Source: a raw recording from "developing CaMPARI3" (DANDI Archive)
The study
CaMPARI is a fluorescent calcium sensor that violet light converts permanently from green to red while calcium is high. Its fluorescence also dims reversibly on binding calcium. To develop CaMPARI3, the authors expressed CaMPARI1 and candidate variants in mice with viral vectors and compared them by two-photon imaging of living visual cortex.

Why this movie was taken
It is one of many recordings made to compare variants, here CaMPARI1 variant 13, delivered by retro-orbital PHP.N-capsid virus. Mouse phpV13-4 (P60, sex unknown) was imaged at 950 nm, 100 µm deep by the recording's name, during visual stimulation of unstored type and timing. Left: fluorescence, darker when calcium rises. Right: same area, fall below each pixel's 85th percentile in this clip, in noise units, 1 (black) to 12 (white). Each of 150 frames averages 12 raw frames (30 Hz), so 0.4 s apart, 0 to 59.6 s; this is raw frames 4240-6039 of 9640. The crop is 172x172 of 512x512 px, enlarged twofold, smoothed in space and time, and placed using the authors' traces, so not a random sample. Scale is not recorded; orientation is uncertain. Motion and bleaching are uncorrected; they, noise, stray light or vessel shadows can also appear on the right.

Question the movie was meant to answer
Does this variant's fluorescence change in visual cortex during visual stimulation, and if so where and when?

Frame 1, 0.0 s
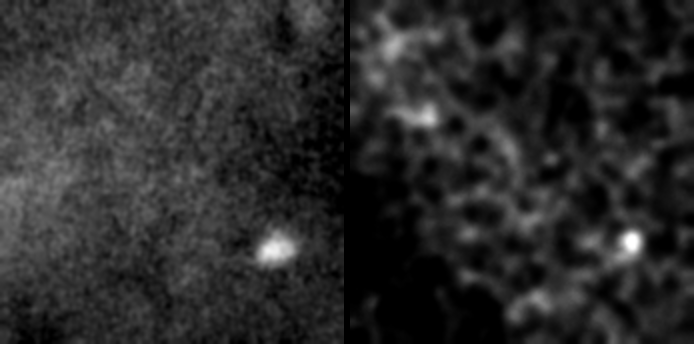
This is superficial visual cortex in a living mouse, about 100 µm down, near the border of layers 1 and 2/3, where neuronal cell bodies lie among neuropil, a felt of dendrites, axons and synapses. Visual drive reaches these cells through synapses; when they spike, voltage-gated channels admit calcium, which pumps and buffers then clear. Calcium binding reversibly dims CaMPARI, so an active cell should darken, then recover over seconds. The recording asks whether variant 13 reports such activity; photoconversion is a separate readout that needs violet light.

At the start, one compact body far outshines the diffuse neuropil around it. It is probably a strongly expressing soma, though a cut dendrite or autofluorescent debris is possible. Its brightness reflects mostly how much sensor it holds, not how active it is. The whole body already sits roughly 15% below its own high level for this clip, allowing for an estimated detector offset, which would fit raised cytoplasmic calcium. The deficit is deepest toward one edge, where a slight tissue shift would add to it. The surrounding neuropil is low as well, by roughly 12% on average although its patchy grain is mostly noise, so the body is not dimming alone and I would not yet call this a cell's own response. One region of brighter neuropil sits near its high level, consistent with low calcium there or simply a small difference in focus.

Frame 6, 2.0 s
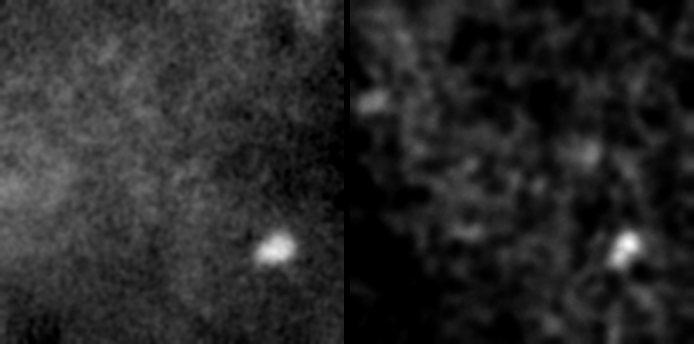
The bright body holds its dimming for the full two seconds, at roughly 14 to 16% below its high level. Within the body the strong spot at one edge weakens and a second focus strengthens, so the deficit map looks like a band. The fractional loss is nevertheless similar in every quarter of the body, as expected for calcium that has spread through the cytoplasm; the band arises partly because brighter pixels yield a larger deficit in noise units. The shift of the spot still fits a slight tissue movement, so both may contribute.

The neuropil recovers only partly. Its deficits weaken by about 40% over the first 1.2 s, then strengthen again a little at 1.6 to 2.0 s. This could be the tail of synchronous synaptic activity, with pumps clearing calcium from dendrites and axons before a small renewed drive, but a small focus change or a change in blood volume would also move many places together. Body and neuropil are both below their high levels throughout, so a shared influence is possible. No clear response to the stimulus can be assigned yet.

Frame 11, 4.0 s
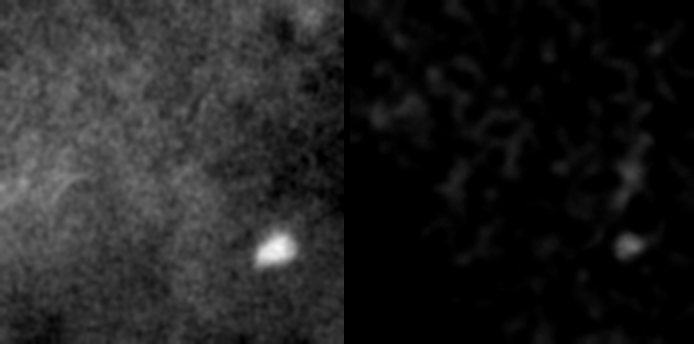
The bright body is now regaining fluorescence. Its deficit, steady to about 2.4 s, shrinks through every later step, from roughly 16% to 8% by 4.0 s, as expected if calcium were being pumped and buffered back toward rest over one to two seconds. One half of the body lags the other by 4.0 s, which uniform clearance would not produce and a small displacement would.

The neuropil recovers over the same interval across nearly the whole field. By 3.6 s a thin curved process, probably a dendrite or axon, stands out in the brighter neuropil where only haze was visible before, and the body's outline looks crisper. Calcium clearance could brighten a process but would not readily sharpen several structures at once, so a small axial movement of the brain is probably contributing. A faint strand of deficit remains near the body, possibly a neurite or a vessel edge.

Body and neuropil keep different depths of deficit but recover together here, so some shared signal acts on both.

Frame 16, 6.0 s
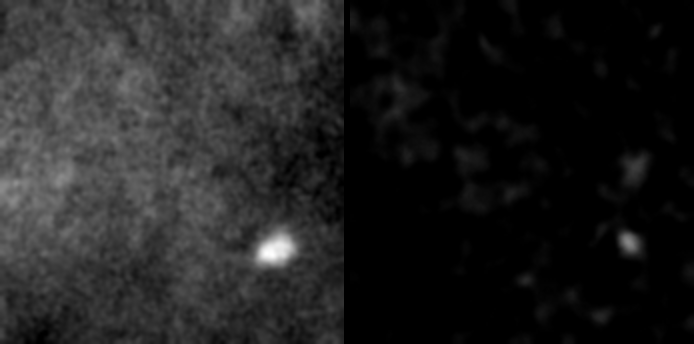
The bright body stops recovering and begins to dim again. Its deficit is smallest at about 4.8 s, then grows through 6.0 s as a compact focus covering only part of the body. A new calcium rise, from spiking or synaptic drive, could do this, but the fall is modest, and a cell-wide rise should dim more of the soma.

Tissue movement remains a strong alternative. The thin curved process that had come into view in the brighter neuropil blurs away from about 4.8 s, leaving a small bright spot, as if the brain were drifting out of that plane. Neuropil deficits, lowest near 4.8 to 5.2 s, also return faintly, though close to noise. The body's earlier recovery therefore looks less like simple calcium clearance than I suggested.

The strand near the body shrinks to an isolated patch in dim neuropil that persists throughout, which weakens the idea of a continuous neurite. Without stimulus times, none of this can be called visually evoked.

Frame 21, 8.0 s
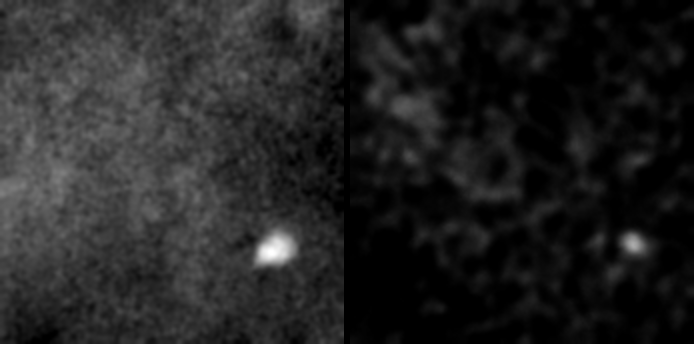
The neuropil now dims across much of the field. Its deficit spreads from about 6.8 s, is wide by 7.2 to 7.6 s and eases slightly by 8.0 s, while the bright body's focal deficit also deepens by about 7.6 s and persists. Shared synaptic drive admitting calcium into many dendrites and axons could do this. So could axial drift or, over seconds, vessel dilation absorbing more light. Within the body, one quarter loses about 15% while the opposite quarter loses only about 3%, which fits a small shift of the tissue better than calcium filling the cell.

The neuropil dimming is uneven in the deficit map. In the upper neuropil, scattered deficits merge by 7.6 s into a compact patch about as wide as the bright body and remain through 8.0 s. This could be a dimly labelled soma or a local dendritic cluster raising calcium, but fluorescence shows no clear cell outline there. The brightest neuropil nearby dims too: it loses at least as much light as the rest, and part of it shows little deficit only because it started above its reference level. The fall is therefore broadly shared, which leaves calcium, drift and blood volume all open.

The isolated patch near the body becomes less conspicuous as deficits spread around it after 6.8 s, but it does not vanish, so a fixed structure such as a neurite or vessel edge remains possible.

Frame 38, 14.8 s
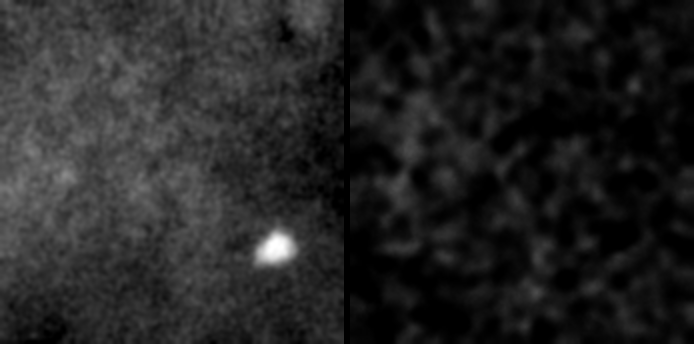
The neuropil finishes one broad dimming, recovers, and begins another. Its deficit deepens a little further to a maximum at about 9.2 to 9.6 s, clears to a minimum near 12.0 s, flickers weakly at 13.2 s, and returns across the field by 14.8 s. Shared synaptic drive followed by clearance could do this, and so could blood volume or a small axial shift.

The bright body keeps its focal deficit to about 10 s, then returns to its high fluorescence by 12.0 s, as expected if calcium were slowly cleared. A return of the body to its earlier position in the focal plane fits equally well, because the deficit stayed heaviest on one side. At 14.8 s the body has dimmed by only a few percent while the neuropil has already fallen clearly. A dark, compact gap, perhaps a vessel or unlabelled soma, becomes more distinct, and a small bright spot reappears in the brightest neuropil, both favouring some movement.

The upper neuropil patch narrows to a small focus by 10.4 s, fades by 12.4 s, and a similar focus appears at nearly the same place at 13.6 s. The patch near the body also stands out again by 9.6 s before vanishing by 12.0 s. Such recurrence makes fixed local structures, active neurites or vessels, more plausible. Without stimulus times, none of this can be called evoked.

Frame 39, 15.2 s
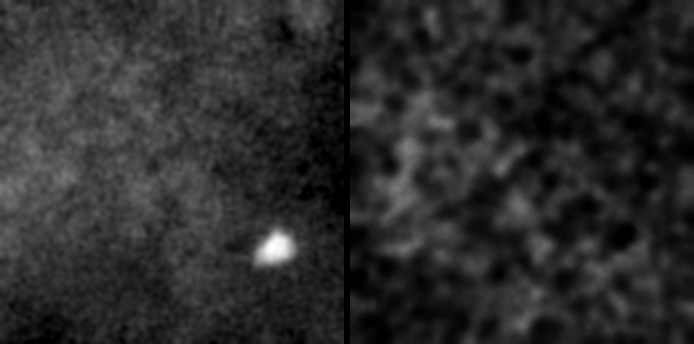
The neuropil dims further and fast. Within 0.4 s its deficits more than double in strength, spread over nearly the whole field and join into irregular bands in the brighter neuropil. Synaptic drive shared by many dendrites and axons, admitting calcium and dimming the sensor, could do this. The bands need not mark the most active processes, because neuropil holding more sensor gives a larger fall in noise units for the same calcium rise.

The bright body joins in more weakly. It loses a further few percent in this step, to roughly 7% below its high level against about 13% for the neuropil, with no distinct focus of its own. Its smaller, later fall could mean that its cytoplasmic calcium rises less than that of the neurites around it, but it does not exclude a field-wide loss of light. Axial drift also remains possible: the dark gap blurs slightly, and a thick soma could tolerate a shift that alters thin processes. No stimulus time links the fall to vision.

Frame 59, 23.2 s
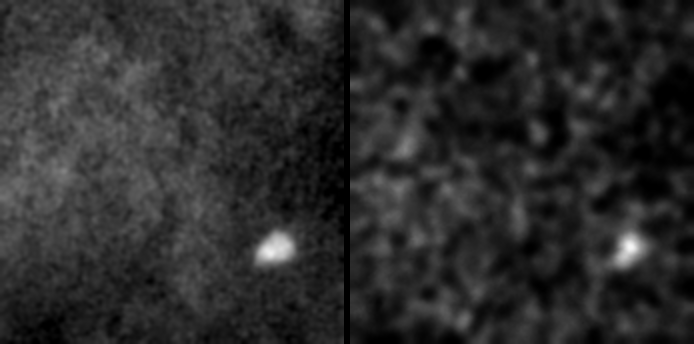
The neuropil completes another cycle. Its deficits peak at about 15.6 s, only about one second after the fall began, then fade slowly: still widespread at 16.4 s, largely clear by 18.0 s and nearly absent at 20.4 s. They return across the field by 23.2 s. Earlier low points near 4.8 and 12 s suggest a rhythm of roughly 8 s. Repeated visual stimuli could produce this by driving shared synaptic input, with pumps clearing calcium in between. Stimulus-linked blood flow could also do so, and stimulus times are missing.

The bright body follows the same cycle with a lag. It is lowest near 16.4 s, about 12% below its high level and a little deeper along one side, and it is still low at 18.4 s after most of the neuropil has recovered. It brightens by 20.4 s and dims again at 23.2 s by roughly 15%, now in all its parts. Such an even fall fits cytoplasmic calcium better than a simple sideways shift would, and the slower recovery could reflect slower calcium clearance in a large soma.

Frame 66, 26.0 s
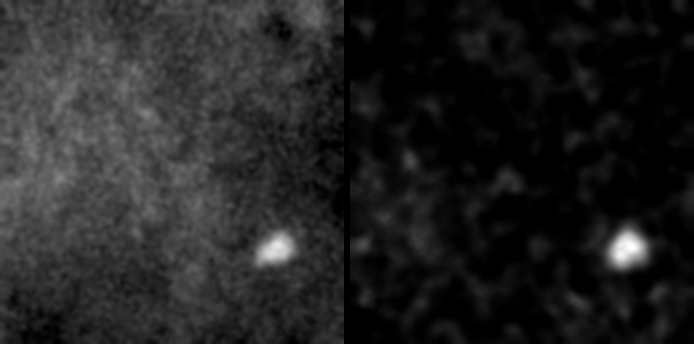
The bright body stays dim while the neuropil around it clears. The neuropil is dimmest at about 23.6 s and has largely recovered by 26.0 s, as pumps clearing calcium from dendrites and axons could explain. The body falls together with it, so that by 23.6 to 24.0 s every quarter of the body has lost roughly 15 to 19%, and it then holds that level to 26.0 s, when its loss is about twice that of the neuropil. The deficit map shows a diagonal band at first and nearly the whole body by 25.6 s, but the fractional loss is already close to even across the body at 24.0 s.

This is the best candidate so far for a somatic calcium rise, probably from spiking: it involves the whole body, and a field-wide light loss would not outlast the neuropil's own dimming here. Axial movement is not excluded. The small bright spot and the dark gap sharpen again from 24.8 s, and the body's bright profile narrows to its smallest at 25.6 s, as if it were slightly out of plane. But at 14.8 s those same landmarks were distinct while the body was near its high level, so focal position alone explains the present dimming less well. Without stimulus times a visual cause remains unproven.

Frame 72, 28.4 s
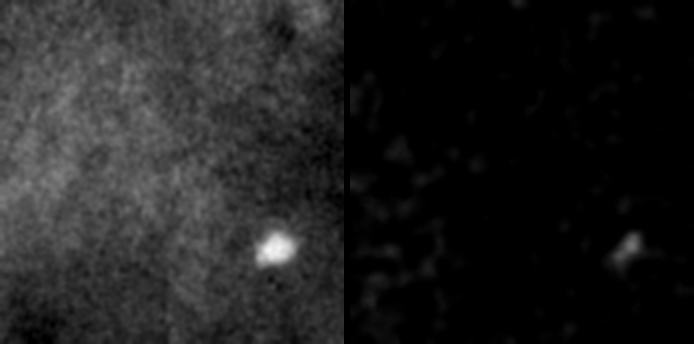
The bright body now recovers from its broad dimming, as expected if spiking stops and pumps and buffers return cytoplasmic calcium toward rest. Its deficit falls fastest from 26.0 to 26.8 s, from roughly 18% to 12%, then fades slowly to about 8% by 28.4 s. A decay of one to two seconds is plausible for calcium clearance combined with sensor unbinding, which is slow in the original CaMPARI1 (PMC6202339).

The recovery is nearly even across the body until about 27.2 s, which supports a cytoplasmic signal; a diagonal band stands out in the deficit map mainly because the brightest part of the body gives the largest fall in noise units. By 28.4 s the remaining loss is less even, and the body's profile widens as it brightens, so tissue movement probably contributes, especially as the small bright neuropil spot blurs again. A faint extension from the body appears at 26.8 s and breaks up by 28.0 s; it could be a proximal dendrite or a shifting edge.

The neuropil is close to another low in deficit by 28.4 s, extending the roughly 8 s rhythm, with only weak patches left in part of the brighter neuropil.

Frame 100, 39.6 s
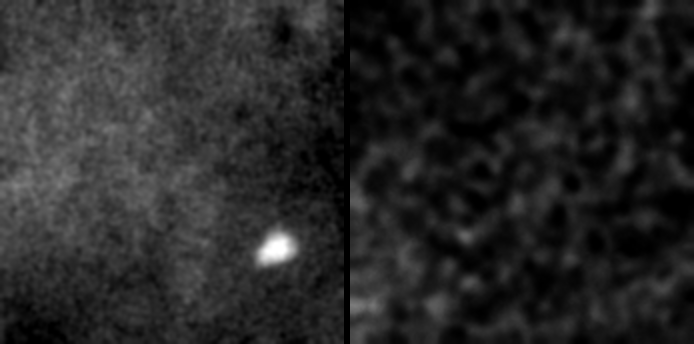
The neuropil passes through another full cycle, and the bright body takes part in it to a varying degree. Neuropil deficits rise within about a second to a peak at 31.2 s, weaken by 32.8 s, almost vanish at 35.6 to 36.8 s, and return across the field by 39.2 to 39.6 s. With earlier peaks near 15.6 and 23.6 s, the spacing stays close to 8 s. Such regularity favours a timed external drive, probably the stimulus, over spontaneous vessel oscillation, which is usually less regular.

At 31.2 s bright neuropil loses about 25 counts and dim neuropil about 15. A fall that grows with brightness fits sensor dimming, blood absorption or a focus change, whereas removing a uniform glow of stray screen light should take the same amount everywhere. The body loses roughly 11% at 31.6 s, nearly as much as the neuropil, but only about 4% at 39.6 s against 11%. A shared signal therefore reaches the body, and something else, either its own calcium or its position in the focal plane, sets how strongly it dims.

The body's deep, prolonged dimming near 26 s does not recur with the neuropil peaks seen here, so that excess was not a reliable response to this rhythm. A small neuropil patch stays low through the trough, perhaps reflecting drift or local blood flow.

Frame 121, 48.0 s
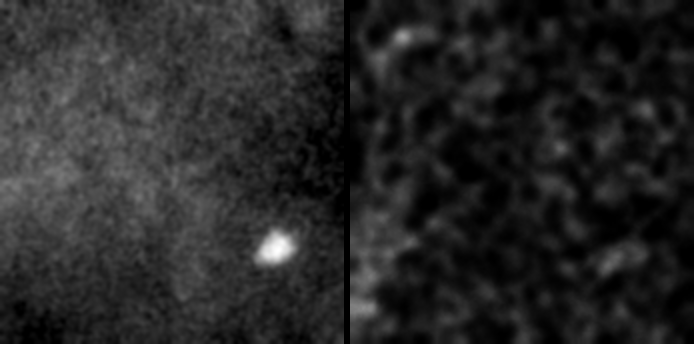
The neuropil completes another cycle, spaced about 8 s from the last. Its deficits thin by 40.4 s, return weakly at 41.2 s, nearly vanish at 43.6 to 44.0 s, and stay slight until 46.4 s. They then strengthen abruptly, covering the field by 47.2 s, and are already easing at 48.0 s. Fluorescence recovers so fully at the trough that sensor loss or bleaching is probably not driving the cycle.

The fall takes about one second and the preceding clearance took three to four. This shape suits synchronous synaptic calcium entry followed by slower pumping and sensor unbinding, although vessel dilation absorbing light can also start within a second or two of a stimulus. The regular spacing alone cannot separate these.

The bright body dims with the neuropil again, by roughly 10% at 47.6 s against about 12% around it. Its edges and one side lose more than its centre, and its profile shifts and blurs slightly at the same moment, so movement probably adds to a shared loss of light; this is not good evidence for spiking. The neuropil patch at the field's edge persists through the trough and then enlarges, suggesting drift or a local vessel added to the shared cycle.

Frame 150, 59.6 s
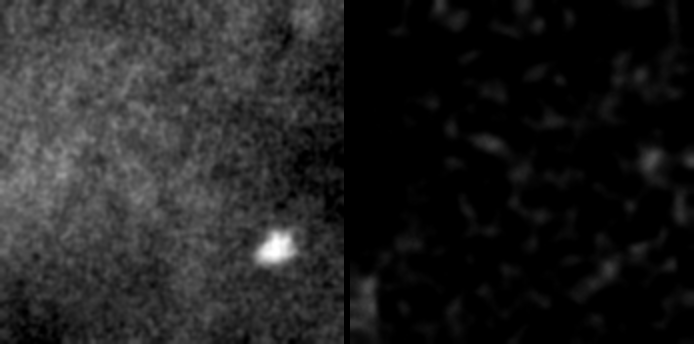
The neuropil ends the clip with one more dimming and recovery, again fast to fall and slow to recover. Deficits are nearly absent at 53.6 s and sparse at 54.4 s, cover most of the field by 55.2 s, then fade over about four seconds to scattered weak patches. The peak fits the roughly 8 s rhythm.

Fast onset and slow recovery suit synchronous synaptic calcium entry followed by clearance and sensor unbinding, although a blood-volume response could look similar. The dark gap blurs around 55.2 s but is distinct again by 56.8 s while neuropil deficits remain, so movement may sharpen the onset but less readily explains the tail.

The bright body dims with the neuropil, by roughly 10% at 55.6 s. One lower side loses about twice as much as the opposite side, and the body shifts and blurs slightly at that moment, so part of this is movement rather than somatic calcium. The body has brightened again by the end, along with the neuropil. The clip therefore supports a repeating signal shared by neuropil and body, probably stimulus-linked, but not a proven calcium response.

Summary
In visual cortex, synaptic drive and spiking admit calcium into neurites and somata, and pumps and buffers then clear it. Calcium binding reversibly dims CaMPARI.

The neuropil dimmed and recovered about every 8 s, with a broad, weaker peak at 7–10 s and sharper ones near 15.6, 23.6, 31.2, 39.4, 47.4 and 55.4 s. The sharp falls took about one second and recovery three to four. It lost about 6% of the recorded counts, or roughly 10% after allowing for an estimated detector offset, and regained its high level between peaks, so bleaching did not drive the cycle.

The bright body, probably a strongly labelled soma, dimmed in the same cycles, by roughly 10% at most peaks but only about 4% near 39.6 s. It clearly exceeded the neuropil at 0–2.4 s and at 23.6–28 s, when all its parts lost up to 15–20% and it recovered later than the neuropil.

Some deficits were deeper on one side, with small shifts or blurring of the body, notably at 5–11, 47.6 and 55.6 s. Tissue movement therefore probably contributed, alongside possible somatic calcium.

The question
Yes, fluorescence changes, and the timing is probably set by the stimulus protocol. The neuropil dims across most of the field about every 8 s and recovers in between. Another recording from this mouse, about 60 µm deeper, dims at the same point in an 8 s cycle counted from the start of recording, and so does one from another mouse carrying variant 18; three other clips show no clear lock. Spontaneous vessel oscillation would not keep such a clock. Stimulus times are not stored, so this remains an inference.

The cause is less certain. In most cycles bright neuropil loses more counts than dim neuropil, which argues against loss of uniform stray light. Blood remains a serious alternative: gratings also lower the apparent fluorescence of calcium-insensitive GFP in superficial visual cortex, an effect attributed mainly to vessels (PMC12119086). A small stimulus-locked movement is also possible.

The bright body gives the best somatic candidate at 23.6–26.8 s, when all of it dims and outlasts the neuropil. It never repeats at that strength. One clip cannot rank variant 13 against others.

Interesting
1. Neuropil and body share most of the cycle, yet the body's share varies from about a third of the neuropil's fractional loss near 39.6 s to about twice it near 26 s. A common signal, synaptic or vascular, may be joined by occasional spiking of this cell. I am confident in the rhythm, but not in a calcium cause. Aligning traces to stimulus times, with a calcium-insensitive fluorophore and a blanked screen as controls, would test it.

2. The body's dimming outlasts the neuropil's at 16–19 and 24–28 s, but not clearly in later cycles. This could reflect slower clearance in a large soma, followed by adaptation or a change in brain state. My confidence is low, since drift could do the same. Motion-corrected volumetric imaging with locomotion and pupil recordings would help separate these.

3. The neuropil falls within about a second but takes three to four to recover, and the shape repeats from about 15 s onward. Slow sensor unbinding, known for CaMPARI1 (PMC6202339), or a lingering blood-volume change could set the tail. My confidence in the shape is moderate and in its cause low. Averaging many stimulus-aligned cycles while measuring vessel diameter would test it.

